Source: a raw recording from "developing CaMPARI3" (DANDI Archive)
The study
CaMPARI is a fluorescent calcium sensor that violet light converts permanently from green to red while calcium is high. Its fluorescence also dims reversibly on binding calcium, the opposite sign to GCaMP. The authors expressed CaMPARI1 and candidate variants in mice with viral vectors and compared them by two-photon imaging of visual cortex.

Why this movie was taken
It is one of many recordings made to compare the sensors; this one is CaMPARI1 (local AAV injection; mouse C10, listed as P60, sex unknown) in primary visual cortex, 160 µm deep by its name, after photoconversion. Whether stimuli were shown is not stated. Excitation was 950 nm; the colour channel is not stated. Left: fluorescence at fixed contrast. Right: same area, fall below each pixel's 85th percentile in noise units, with dimming white. The clip covers 0 to 39.73 s in 150 frames, about 0.27 s apart, each averaging 8 raw frames, with smoothing in time and space, so brief events are blurred. It was placed around the clearest local dip in the authors' traces, so it is not a random sample. Motion and bleaching were not corrected; movement, stray light or vessel shadows can also show. Scale is not recorded; orientation may be rotated or mirrored.

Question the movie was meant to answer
Does CaMPARI1 fluorescence change over time in this field after photoconversion, and if so where, when and for how long?

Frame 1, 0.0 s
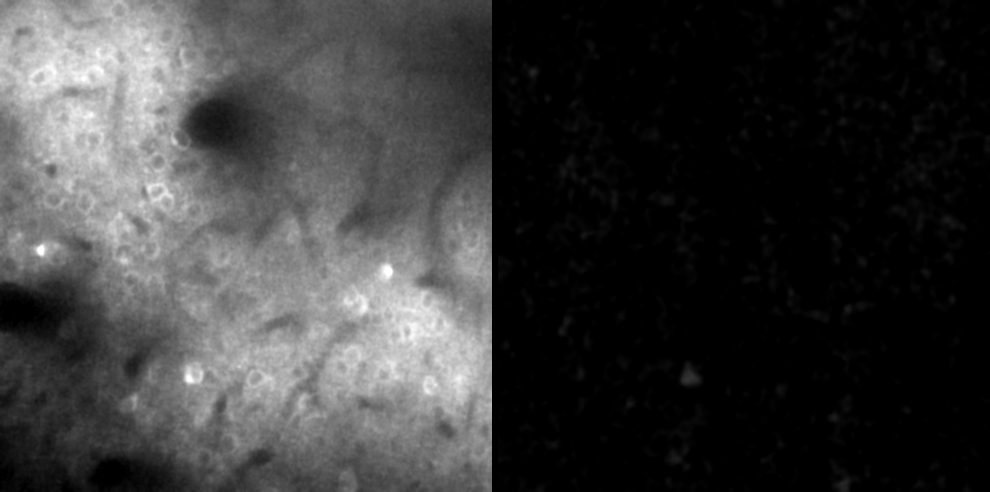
Neurons in the upper layers of mouse visual cortex are carrying CaMPARI1, a circularly permuted fluorescent protein coupled to calmodulin and a calmodulin-binding peptide. When a neuron fires, calcium enters through voltage-gated channels and binds calmodulin, and the sensor dims until pumps and exchangers clear the calcium. Violet light during high calcium converts the sensor permanently. That step is already done here, so the recording asks whether the reversible dimming still reports activity.

Many somata appear as rings, because the sensor fills the cytoplasm and is largely kept out of the nucleus, as CaMPARI's design intends. The haze between them is probably neuropil, the mesh of labelled dendrites and axons. A few compact, filled bodies outshine the rest; they may be heavily expressing or unhealthy cells with sensor in the nucleus. Blood vessels contain no sensor and appear as dark streaks and spots, and the broad dark patches are probably shadows of larger vessels above. Uneven viral spread could add to the patchy brightness.

At this moment the population sits near its bright, low-calcium baseline, with almost no dimming. One of the brightest somata, in the lower part of the field, is slightly below its own high level. That could be modest calcium or a small tissue shift, and one frame cannot separate them.

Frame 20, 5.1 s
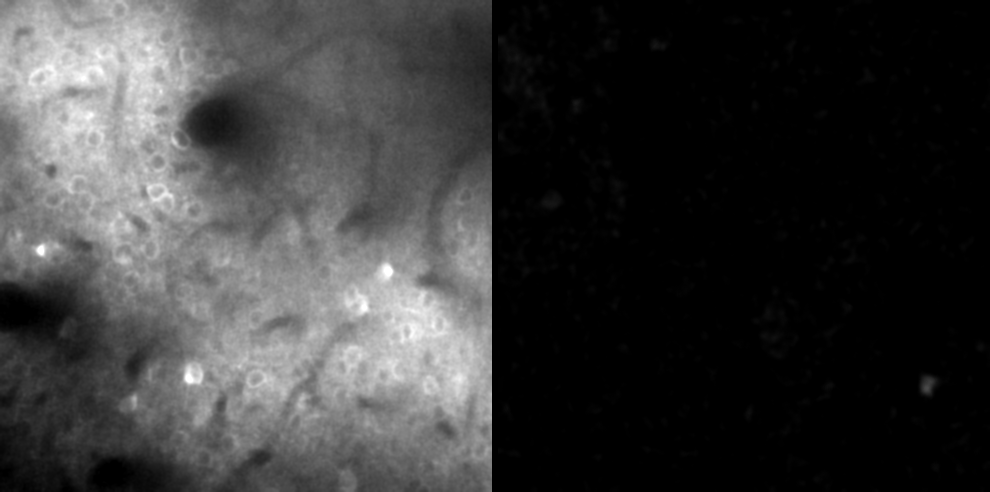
One neuron in the lower right of the field is probably now loading with calcium. Its ring-shaped soma begins to dim faintly by about 4.3 s, and by 5.1 s its cytoplasm is clearly less bright than at the start, while neighbouring somata hold their level. Loss confined to one cell argues against a field-wide shift or stray light, though a small local movement is not excluded. In cortical neurons, such a build-up over a second or so usually reflects a run of spikes whose calcium adds up faster than it is cleared, but the averaging here also slows the apparent onset.

The bright soma that began slightly low regained its level within about 1.6 s. That fits calcium clearance and release from the sensor, but also tissue settling back. Between these episodes, near 3.5 s, almost the whole population sits at its bright baseline. A faint patch of neuropil also dims at 5.1 s, too weakly to call activity.

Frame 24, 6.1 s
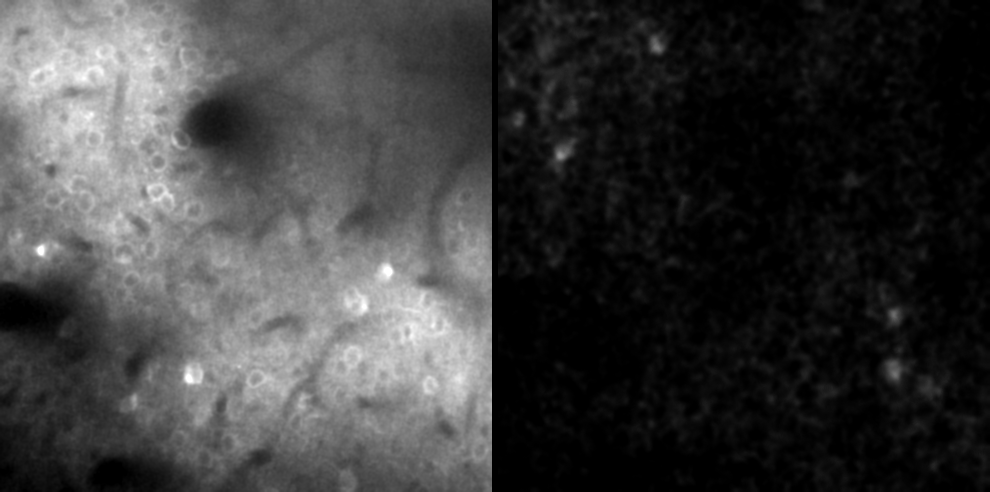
Activity is probably spreading from one cell to a loose group of neurons, with the surrounding neuropil joining in. The first neuron eases only slightly, from about 7% to 6% below baseline by 5.6 s, and then levels off as the tissue around it begins to dim, so clearance and new entry may be nearly balanced there. Meanwhile a soma near the upper edge dims clearly by 5.6 s. A spot in the upper left and others close to the first neuron appear by 5.9 s and strengthen at 6.1 s, at least one of them on a ring-shaped soma.

Fainter, grainy dimming rises around them, first in the upper left and then across much of the labelled tissue. In cortex, neuropil signals often follow shared synaptic input and firing in many dendrites and axons, so this may be the start of a population event. A small shift in depth or a change in light could also produce the diffuse part, but the staggered, local onsets are harder to explain that way.

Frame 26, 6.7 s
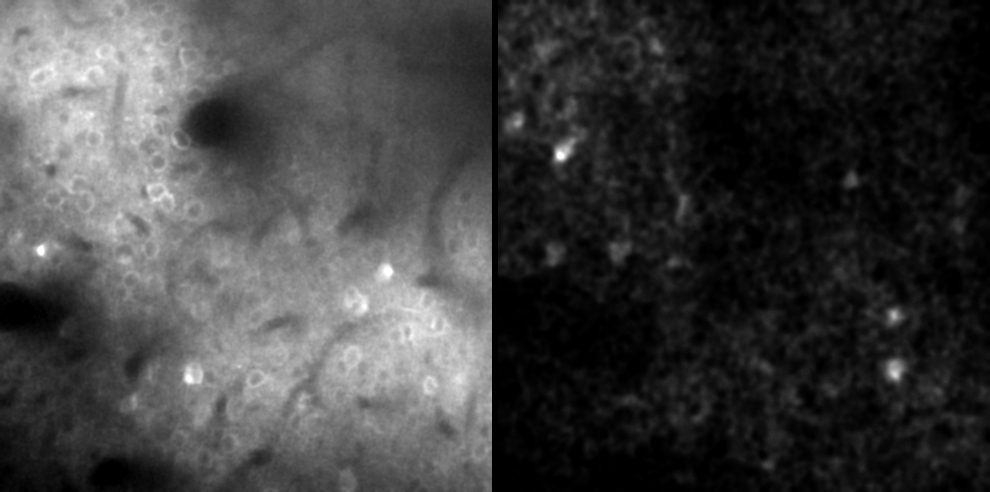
Calcium is probably still building in a loosely shared population event, but individual neurons keep their own timing. The upper-left spot deepens steadily to about 19% below its baseline by 6.7 s, and two in the lower right deepen too, suggesting that calcium is entering these cells faster than they can clear it. The soma near the upper edge instead levels off at 9–10% while the tissue around it goes on dimming, so its own calcium entry has probably slowed. A single change in light would move these cells together.

More sites join below the upper-left spot, at least one on a ring-shaped soma. A narrow streak also appears nearby; it could be a dendrite loading with calcium or the rim of a soma, and sideways movement of the field is too small to create it.

Neuropil dimming reaches about 5% across the labelled tissue, with nearly the same fractional loss in the paler, shadowed tissue, where the noise hides it. In mouse visual cortex, neuropil fluctuations are coherent over at least 200 µm (PMC5519560), so an even loss fits shared input to dendrites and axons. A change in excitation, or in light absorbed by blood, would also be even, so the diffuse part remains uncertain.

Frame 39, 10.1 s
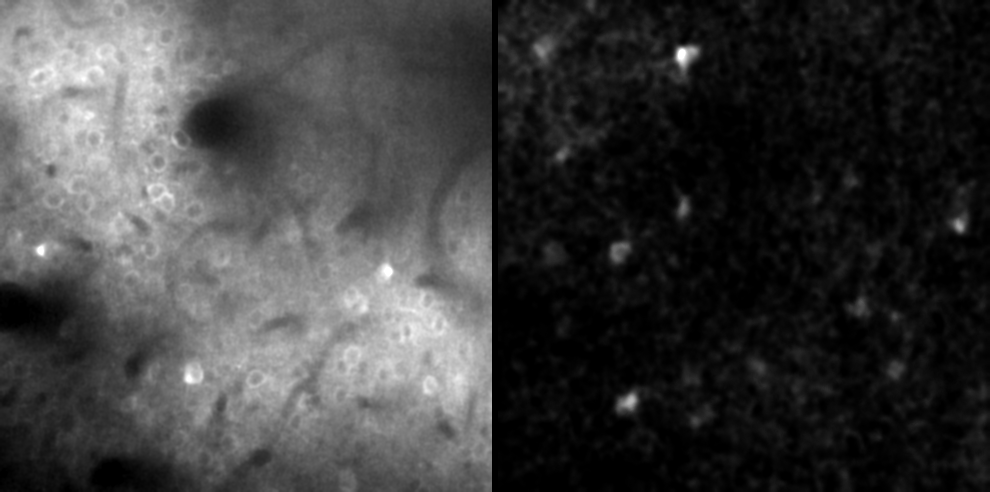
The shared event passes its peak while individual neurons start and stop on their own schedules. Neuropil dimming is deepest at about 8.0–8.5 s, near 6%, and has eased to about 4% by 10.1 s, suggesting that input and firing across many processes are falling but that much calcium, or sensor still holding it, remains. The paired lower-right neurons recover over roughly two seconds, as do the upper-left spot and its neighbours, but a ring-shaped soma below that spot stays dim throughout. Such long dimming suggests repeated spiking, prolonged by CaMPARI1's slow calcium release (PMC6202339).

Other cells build more slowly: one low in the field and one near the right edge become prominent from about 7.2 s, and one in the upper left deepens until about 9.3 s. Near the upper edge, a ring-shaped soma plain at 6.7 s loses about 20% of its fluorescence, most of it after 9.3 s, and has nearly vanished into the haze by 10.1 s. That is probably a fresh burst, arriving as the shared event wanes.

The narrow streak persists and briefly extends into a thin process, and a diagonal line trails from the upper-left spot. Both look like dendrites carrying calcium. The field stays steady sideways, so displaced cell edges are an unlikely cause.

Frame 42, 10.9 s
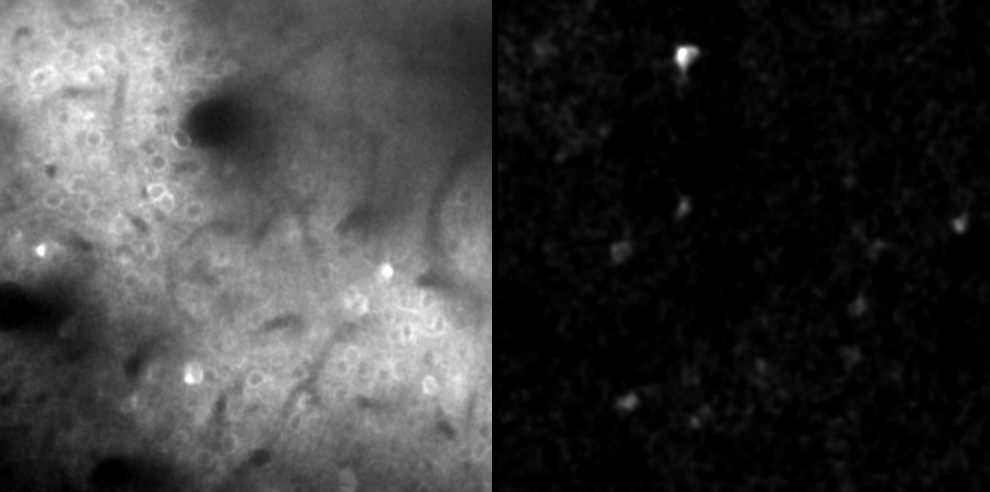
Calcium is now falling across most of the active population, while one neuron reaches its own late peak. The ring-shaped soma near the upper edge is deepest at about 10.4 s, some 23% below baseline, and has recovered only slightly by 10.9 s, with a short tail that may be the base of a dendrite. Its burst has probably just ended or weakened, leaving calcium to be cleared.

The upper-left neuron that deepened until 9.3 s, the low one and the long-dimmed ring-shaped soma all recover partway, the first of them fastest. In the last cell the remaining dimming is itself roughly ring-shaped, which supports calcium acting on cytoplasmic sensor. The nearby streak and the right-edge cell fade less.

Neuropil dimming wanes too, to roughly half its peak. Light or focus returning to baseline could contribute, but the unequal recoveries fit cells with different recent firing and calcium clearance.

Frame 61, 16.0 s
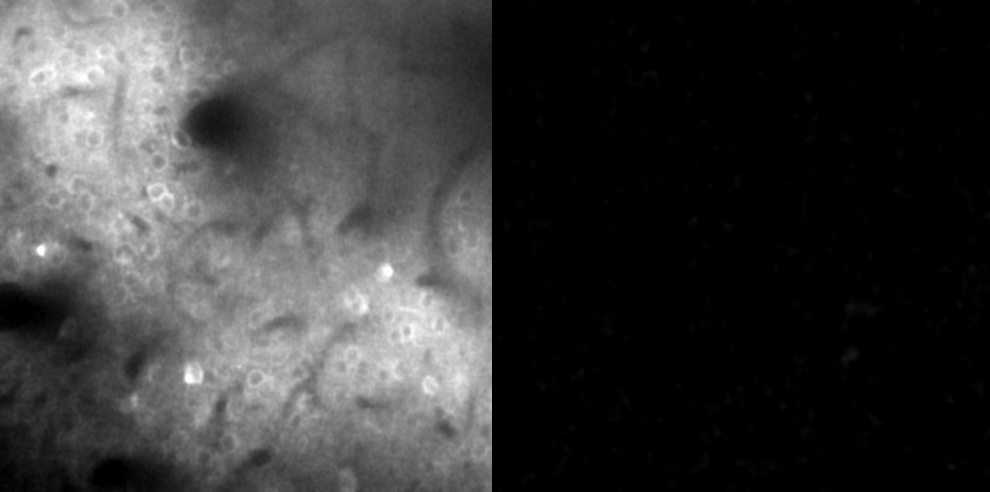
Most of the active neurons have now cleared their calcium, returning the population to its bright baseline. The neuron near the upper edge loses half of its dimming by about 11.7 s, then recovers more slowly, with about 5% left at 13.3 s and 2% at 14.4 s; its ring is visible again by 16.0 s. This probably reflects the end of spiking, then pumping of calcium from the cytoplasm and slow release from the sensor.

The streak fades mostly by about 12.3 s, and the right-edge cell more slowly, by about 14.9 s. Their recovery argues against bleaching and against a lasting change of focus.

Quiet is not uniform. The low cell recovers most of the way by 12.8 s, then dims again to about 11% at 14.4 s, probably from a second burst. A ring-shaped signal near the lower edge dims by about 10% around 13.6 s, and another upper-edge site also appears briefly. These local events ride on a slight, widespread dip of about 1% at 13–14 s, which may be weak neuropil activity or a change in light. By 16.0 s only faint traces remain in the lower right.

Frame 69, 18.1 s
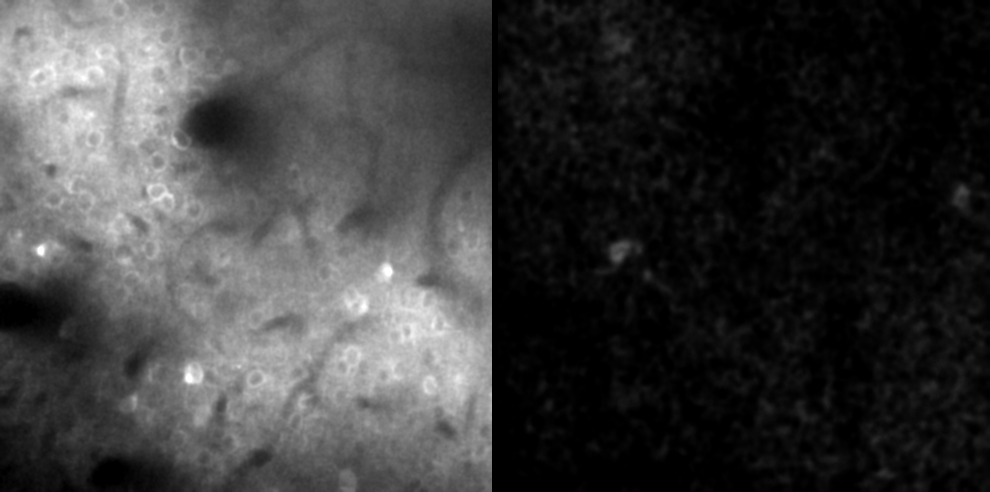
A second loosely shared rise in calcium is probably beginning after the quiet spell, about 12 s after the first. The last lower-right traces are gone by 16.8 s, when nearly the whole population sits at its bright baseline. Faint dimming then starts in the upper left, including a patch near the upper edge, at 17.1–17.3 s. By 17.9–18.1 s a weak, grainy dimming of the neuropil reaches much of the labelled tissue, as in the first event.

Individual neurons rise with this haze rather than clearly after it; any lag is shorter than one frame. The ring-shaped soma in the left half that stayed dim through the first event loses about 12% by 18.1 s, its ring sinking toward the surrounding neuropil. A thin diagonal line beside it may be a dendrite loading with calcium. A right-edge cell strengthens too, just above the one that outlasted the first event; it had itself dimmed at about 7–8.5 s. The matching starts suggest shared synaptic drive reaching fine processes and somata together, although a slight depth shift or light change could also produce the diffuse part.

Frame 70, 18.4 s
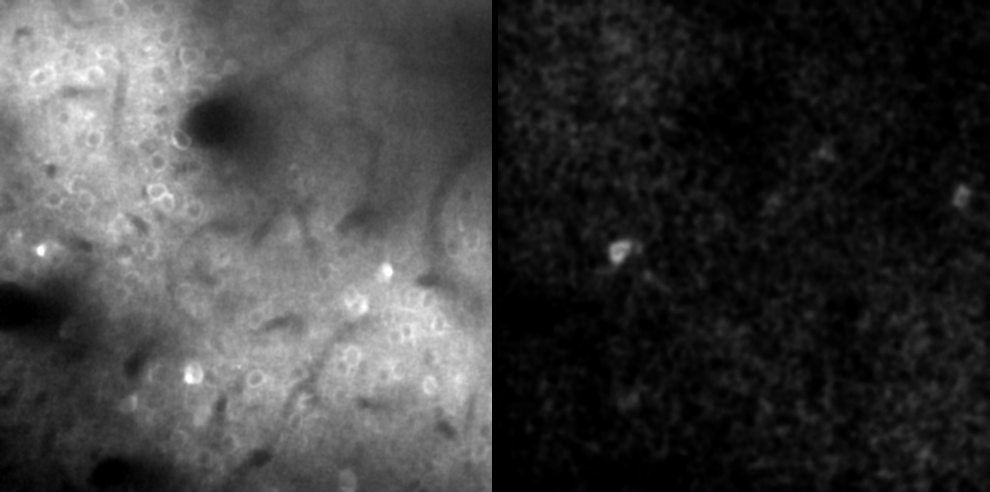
Calcium is probably still climbing in the left-half neuron, faster than its pumps and exchangers can clear it. Within about 0.3 s its fluorescence falls from about 12% to 17% below baseline, forming a thick, uneven ring of dimming around a weaker centre. That pattern fits calcium acting on sensor in the cytoplasm, with little sensor in the nucleus, and a continuing run of spikes would explain the steep rise. A sideways shift would darken one edge rather than most of the ring, and the field hardly moves.

The diagonal line beside this cell and a small spot next to its soma gain little beyond the haze. The line may therefore belong to another neuron, or be a dendrite gaining less calcium than the soma.

The shared rise is steep too. The right-edge cell deepens from about 10% to 13%, and a cell right of the large vessel shadow reaches about 11%, well beyond the tissue around it. Neuropil dimming grows by about 1.3 percentage points, from roughly 3% to 4–5%, so the second rise is still building fast and drawing in scattered neurons.

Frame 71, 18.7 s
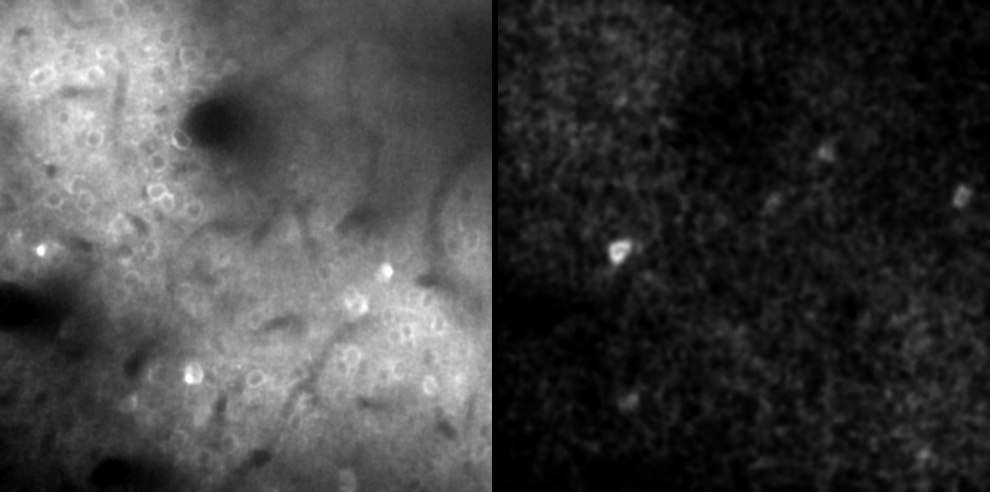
The left-half neuron is still gaining calcium, probably because its spiking continues to outpace clearance. Its loss reaches about 20% by 18.7 s and keeps a weaker centre, so it still follows the cytoplasm. The step, about 3.5 percentage points against 5 in the previous interval, is smaller, which could mean that entry is slowing or that the sensor is approaching its own limit.

The diagonal line beside it no longer stands out from the deepening haze while the soma climbs. That gives no support for a dendrite of this cell, though a weak process could simply be hidden.

Scattered neurons keep loading. The cell right of the large vessel shadow and the right-edge cell are now about 15–16% below baseline, one low in the left half strengthens, and a weak spot appears near the lower-right corner. Neuropil dimming also goes on deepening, by about one percentage point. The second rise is therefore recruiting cells and fine processes together, each cell at its own depth, which uniform light loss would not explain.

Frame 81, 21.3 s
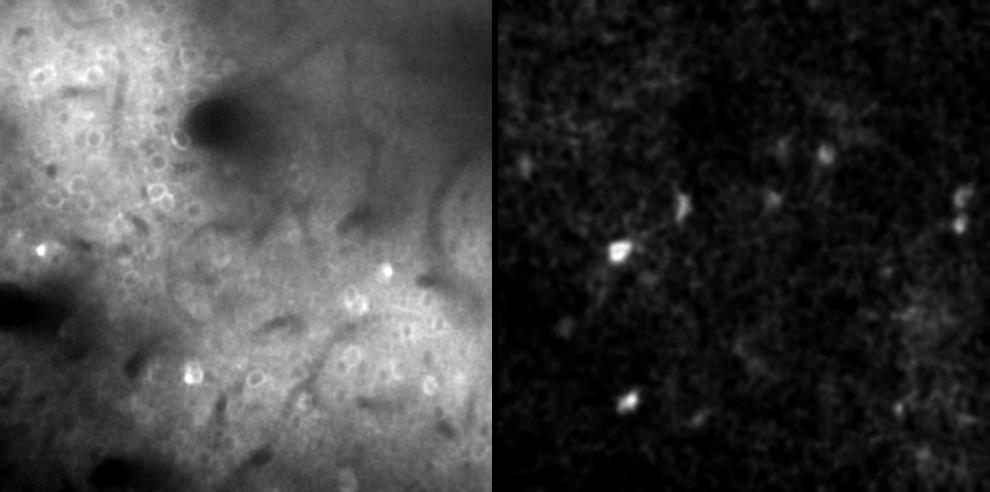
The shared rise passes its peak, while several recruited neurons keep their calcium high. Neuropil dimming strengthens until about 19.2–19.5 s, to 6–7%, then eases slowly; roughly two-thirds of it remains at 21.3 s, most in the lower right. Somata hold on longer than the haze, as in the first event, probably through continued spiking and slow calcium release from the sensor. Light or focus returning to baseline could explain part of the diffuse decline, but not the cells that keep dimming.

The low left-half cell dims steeply to about 21% by 20.3 s, and its body sinks into the haze. The right-edge cell that outlasted the first event joins just below the other one by 19.2 s and strengthens to about 17%, while a left-edge site rises and then fades.

The left-half neuron levels off near 23–24% below baseline from 19.2 s, so entry and clearance may be balanced or the sensor near its limit. A growing crescent nearby, beside a ring-shaped soma, lies where the first event's streak was. It loses about 13% and the field barely moves, so it is probably the same process or cell rim loading again.

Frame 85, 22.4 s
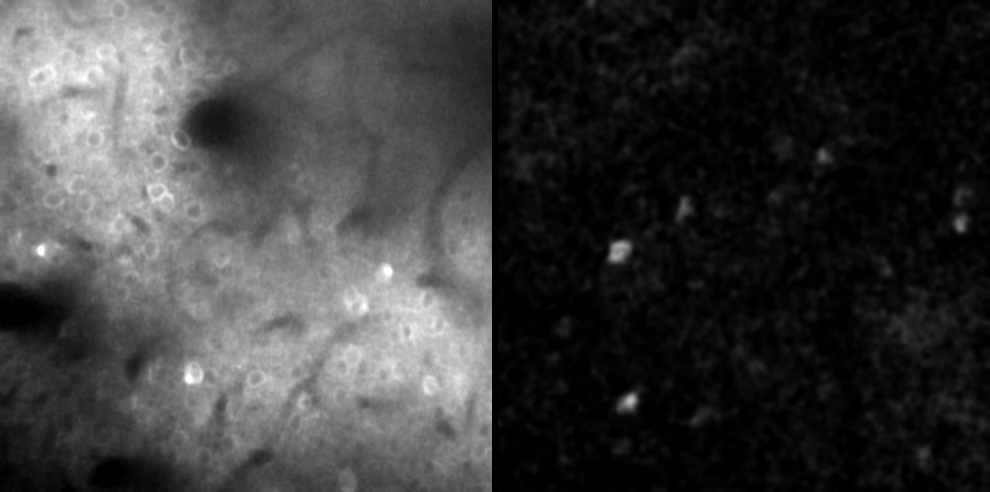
Calcium is now falling across the recruited neurons, probably because spiking has slowed or stopped and pumps and exchangers are catching up. The left-half neuron brightens from about 24% to 17% below baseline over about a second, while the weaker centre of its dimming returns, again matching cytoplasmic sensor. The low left-half cell recovers to a similar level, so some calcium, or sensor that has not yet released it, remains in both.

Recovery is unequal. The smaller site right of the large vessel shadow loses nearly half of its dimming, its brighter neighbour and the crescent about a quarter, and the upper right-edge cell fades more than the site below it. Faint lines beside the left-half neuron disappear into the mottle, too weak to show whether they belong to it.

Neuropil dimming also wanes, to about half its peak and slightly stronger in the lower right. Returning focus or light could contribute to this common decline, but not easily to the differing rates. No new cell clearly joins.

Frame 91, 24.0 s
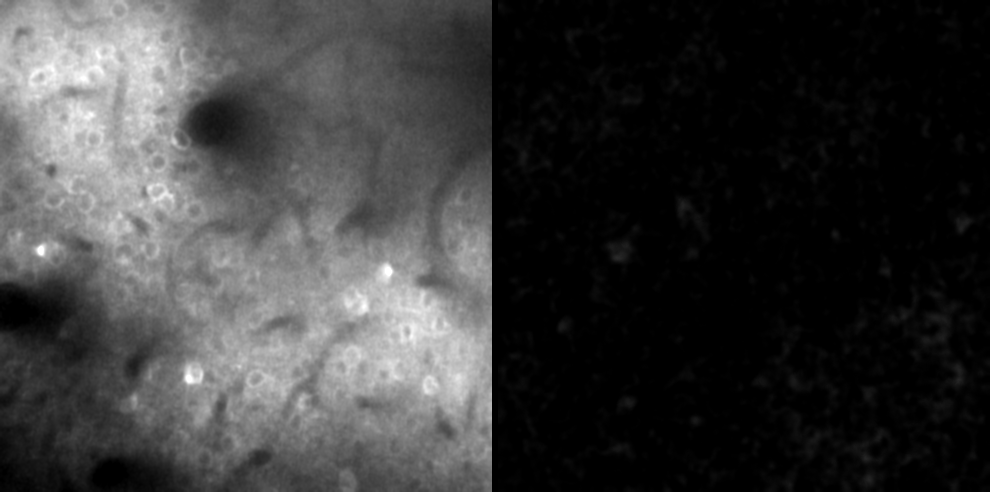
The second shared event is ending, as the recruited neurons clear their calcium and the sensor returns to its bright form. The left-half neuron recovers smoothly, from about 17% to 9% below baseline by 23.5 s and 6% by 24.0 s, and its ring stands out from the neuropil again. The low left-half cell starts from a similar level and recovers almost in parallel, to about 5% at 24.0 s. Halving in about a second in both cells suggests that little new calcium is entering and that the decay is set by clearance and slow release from the sensor. The upper right-edge cell is nearly back at baseline, whereas the one below it and the cell right of the large vessel shadow keep 4–6%. This return of the bright level again argues against bleaching.

The crescent fades too, leaving a faint diagonal line by 23.7–24.0 s that may be a dendrite with residual calcium. Weak, grainy dimming of about 2% persists in the neuropil, slightly more in the lower right, so any remaining activity there is local, though a slight tilt or focus change could look similar.

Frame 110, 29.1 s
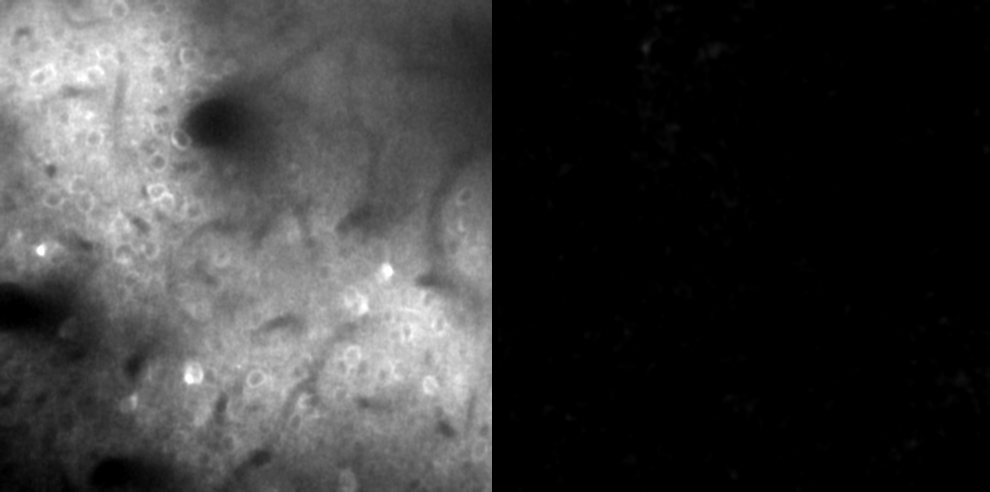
The population has returned to its bright, low-calcium baseline, interrupted only by a weak, brief dip in the neuropil. The neurons of the second event lose most of their remaining dimming by about 24.5–24.8 s, as expected once spiking stops and the sensor gives up its last calcium.

A grainy dimming then returns from about 25.6 s, reaches nearly 3% at 26.4–26.7 s, and is mostly gone by 28.3–28.8 s. Unlike the two earlier hazes, it recruits almost no somata. Shared synaptic input, or activity in axons from elsewhere, could raise calcium in fine processes without driving many local cells to spike. But the fractional loss is nearly the same in bright and shaded tissue, so a small change in light is at least as plausible for so faint a signal.

One small site at a bright soma in the lower right dims through 26.7–27.5 s and weakens by 28.3 s; it may be modest firing. By 29.1 s only traces remain, mainly near the upper edge.

